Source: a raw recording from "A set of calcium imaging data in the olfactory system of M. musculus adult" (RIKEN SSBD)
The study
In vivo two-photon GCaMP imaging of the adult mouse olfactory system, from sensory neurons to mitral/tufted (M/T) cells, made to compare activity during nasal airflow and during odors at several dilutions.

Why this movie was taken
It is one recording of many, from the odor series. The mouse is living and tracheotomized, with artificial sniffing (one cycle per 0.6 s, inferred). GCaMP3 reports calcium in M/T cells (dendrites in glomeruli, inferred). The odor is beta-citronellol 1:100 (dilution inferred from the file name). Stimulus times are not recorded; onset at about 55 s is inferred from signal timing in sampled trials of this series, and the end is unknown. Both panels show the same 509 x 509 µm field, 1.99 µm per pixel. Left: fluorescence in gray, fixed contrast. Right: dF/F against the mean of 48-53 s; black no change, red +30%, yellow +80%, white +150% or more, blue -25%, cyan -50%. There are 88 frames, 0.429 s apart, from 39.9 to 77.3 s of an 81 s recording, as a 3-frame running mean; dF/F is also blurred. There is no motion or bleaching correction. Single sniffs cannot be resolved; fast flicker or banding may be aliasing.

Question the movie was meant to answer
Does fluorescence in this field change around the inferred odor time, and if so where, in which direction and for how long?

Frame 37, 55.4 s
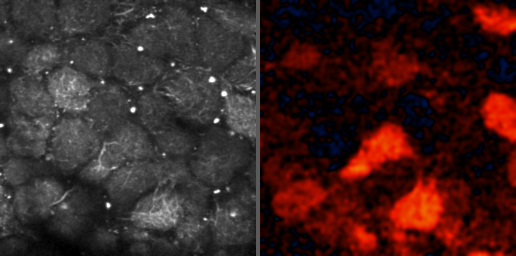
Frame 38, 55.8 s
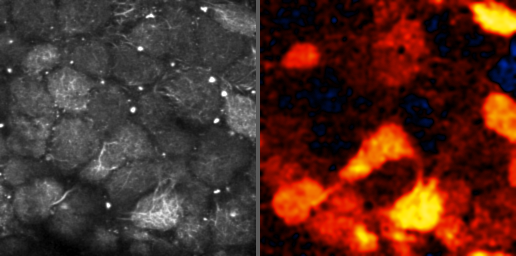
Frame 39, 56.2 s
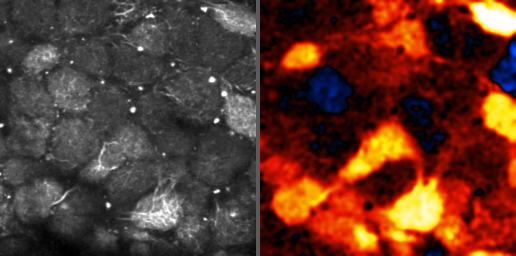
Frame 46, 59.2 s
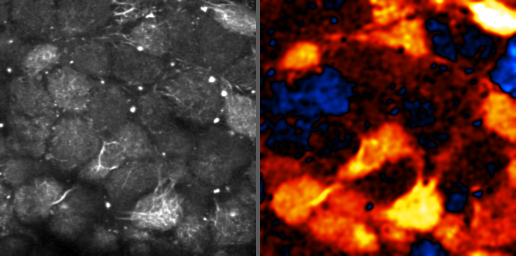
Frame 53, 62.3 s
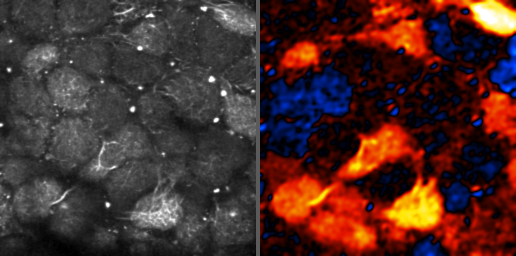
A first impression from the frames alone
Undershoot depth seems to follow how much a glomerulus adapted during odor, not how strongly it was excited. Seen: the right-edge glomerulus sags most during odor (about 100% at peak, near reference by 67.8 s) and then falls deepest (35-40% below). The dendrite-rich and small upper-left glomeruli roughly halve and fall about 20% below. The branched-dendrite and lower-left glomeruli sag less and dip less. The corner glomerulus barely sags and shows no clear undershoot despite the largest response. Inference: one slow subtractive process (receptor fatigue, presynaptic GABA-B inhibition or interneuron inhibition) may build under the excitation and be unmasked when odor leaves. The notes report that excitation strength fails to predict undershoot but do not name sag as the better predictor. Limits: six glomeruli, one trial here, and the corner is clipped at the top of the scale, so its sag may be hidden.

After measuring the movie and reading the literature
After-odor dips do not clearly follow response fading
In one mouse, 6 of 14 odor-excited regions dimmed by more than 5% after the odor stopped, repeatably over three trials, but how much a response had faded during the odor ranked the dips little better than chance.

What could not be tested comes first: no sensory-axon, drug, blank or other-odor recording was available, so neither the reader's mechanism nor mine can be decided. All counts come from one field in one mouse.

When beta-citronellol reaches the nose, many glomeruli brighten for about 12 s and fade to different degrees. After offset, 6 of 14 excited regions end more than 5% below baseline. The first reader proposed that those which fade most fall deepest.

The large dips are real. Using unclipped fluorescence in three registered trials, the right-edge glomerulus falls 29-34% each time, and dips repeat between trials (r 0.94-0.99). The 3-frame averaging is too short to create dips lasting 8 s, and color clipping was bypassed. Uncorrected drift is a limit: 2 of 7 unexcited glomeruli also fall 8-11%, declining from before the odor, and puncta dimmed 7% in one trial. Dips of up to about 10% may therefore be drift.

For the reader's six glomeruli the ranking holds (rho -0.94), but the corner was misread: unclipped it sags 36-42%. Over 14 regions sag is weak (rho -0.27, p 0.36), ordering 56 of 91 pairs, no better than peak at 57. Of 7 regions sagging at least 40%, 4 have no dip beyond 5%. Against this rejection, the sag sign is negative in 20 of 20 segmentations (-0.13 to -0.47) and in the last seconds reaches -0.54, so a modest relation remains possible. A single linear subtractive process fits poorly, because fading (tau 3.5 s) and recovery (tens of seconds) differ in the right-edge glomerulus.

Resting brightness orders the dips better: rho -0.85, 75 of 91 pairs, and in 20 of 20 segmentations. This predictor was found post hoc, and its bootstrap advantage touches zero. I suspected it marks ongoing activity that can be lost. A further test weakened that: brightness of surrounding tissue also predicts dips (-0.63), whereas contrast with the surround hardly does (-0.23). Depth, shading or expression may explain it.

The record is silent and the likely source paper could not be opened. The nearest paper opened, PMC8059884, shows varied adaptation and input-linked suppression among M/T glomeruli. What is left here is a repeatable set of post-odor dips whose depth fading does not clearly predict; their cause is open.

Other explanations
1. One slow subtractive process unmasked at offset (the reader's). For: rho -0.94 over six; sag sign negative in 20 of 20 segmentations. Against: dip per signal lost is not constant (-0.53 to above zero); right-edge fades with tau 3.5 s but recovers over tens of seconds (40 s by extrapolation), where one linear process gives one time constant. Nonlinear or two-stage forms not excluded. About 0.2.
2. Receptor-level adaptation lowering airflow-driven input, differing by receptor: compatible with PMC4585128; no axon data, untested. About 0.35.
3. Presynaptic GABA-B or interneuron inhibition: untested, no pharmacology. About 0.25.
4. Focus, bleaching, drift: unexcited tiles have median change -0.8%, structure is kept (r 0.978-0.987). Against my reading: bright puncta fell to 0.93 in trial 1 (0.97 and 1.01 in trials 2, 3); right-edge fine structure correlates only 0.75-0.82; two unexcited left glomeruli fall 8-11% with a decline starting before odor. Dips of up to about 10% could be drift; the right-edge, upper-left and (in 2 of 3 trials) dendrite-rich dips exceed it. As cause of the largest dips, about 0.1.
5. Slow GCaMP3 or odor-clearance tail masking dips: the corner and (105,236) still decay late, and the sag relation strengthens late. About 0.3 as reason the sag rule looks weaker than it is.
6. Shading, depth or neuropil dilution producing the brightness relation: surround -0.63, contrast -0.23. Dilution alone cannot make (105,236) positive and dim regions respond strongly. About 0.4.

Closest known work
Nearest: PMC8059884 (passages opened), glutamate and calcium imaging of M/T glomeruli. Same: adapting, facilitating and suppressive dynamics differ by glomerulus, and suppression below baseline mostly accompanies reduced glutamate input. Differs: short odors; passages read do not relate post-odor dip to sag or brightness. Left as new: only a ranking of post-odor dips in one field, cause unknown.
PMC4585128 (passages opened): 30 s odor lowers later M/T glomerular responses for minutes, attributed to the periphery; tests later responses, not post-offset baseline.
PMC5719977 (passages opened): Thy1-GCaMP3 mitral cell bodies adapt to background odors; no post-odor baseline analysis in passages read.
PMC13116878 (passages opened): stable unequal basal activity of glomeruli, partly airflow-driven; awake, ratiometric; no dip analysis in passages read.
PMC11908152 (passages opened): suppression grows with excitation over concentration; different question.
PMC7198493 (passages opened): OSN silencing in OMP knockouts; a lead only.

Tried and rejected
Sag over six regions (-0.94) vs 14 (-0.27). Signal lost (-0.30) and peak (-0.29) as predictors. Alternative windows and subsets: sag -0.07 to -0.70, strongest at 74-77 s. Segmentation sensitivity: 20 settings, sag -0.13 to -0.47, brightness -0.74 to -0.92. Ongoing-activity reading of brightness: weakened by surround (-0.63) and contrast (-0.23); within-region pixel relation is inconsistent (-0.88 to +0.54, 11 of 14 negative); in 7 unexcited glomeruli brightness vs dip is -0.57, p 0.18, and in 208 unexcited tiles -0.24. Brightness failures: the corner and (138,235) have equal brightness (0.20) but +3% and -7%. Trial-to-trial sag vs dip within regions: -0.29, three trials, too few. Saturation of corner: 1.8% of pixels or fewer. Literature searches found no direct match.

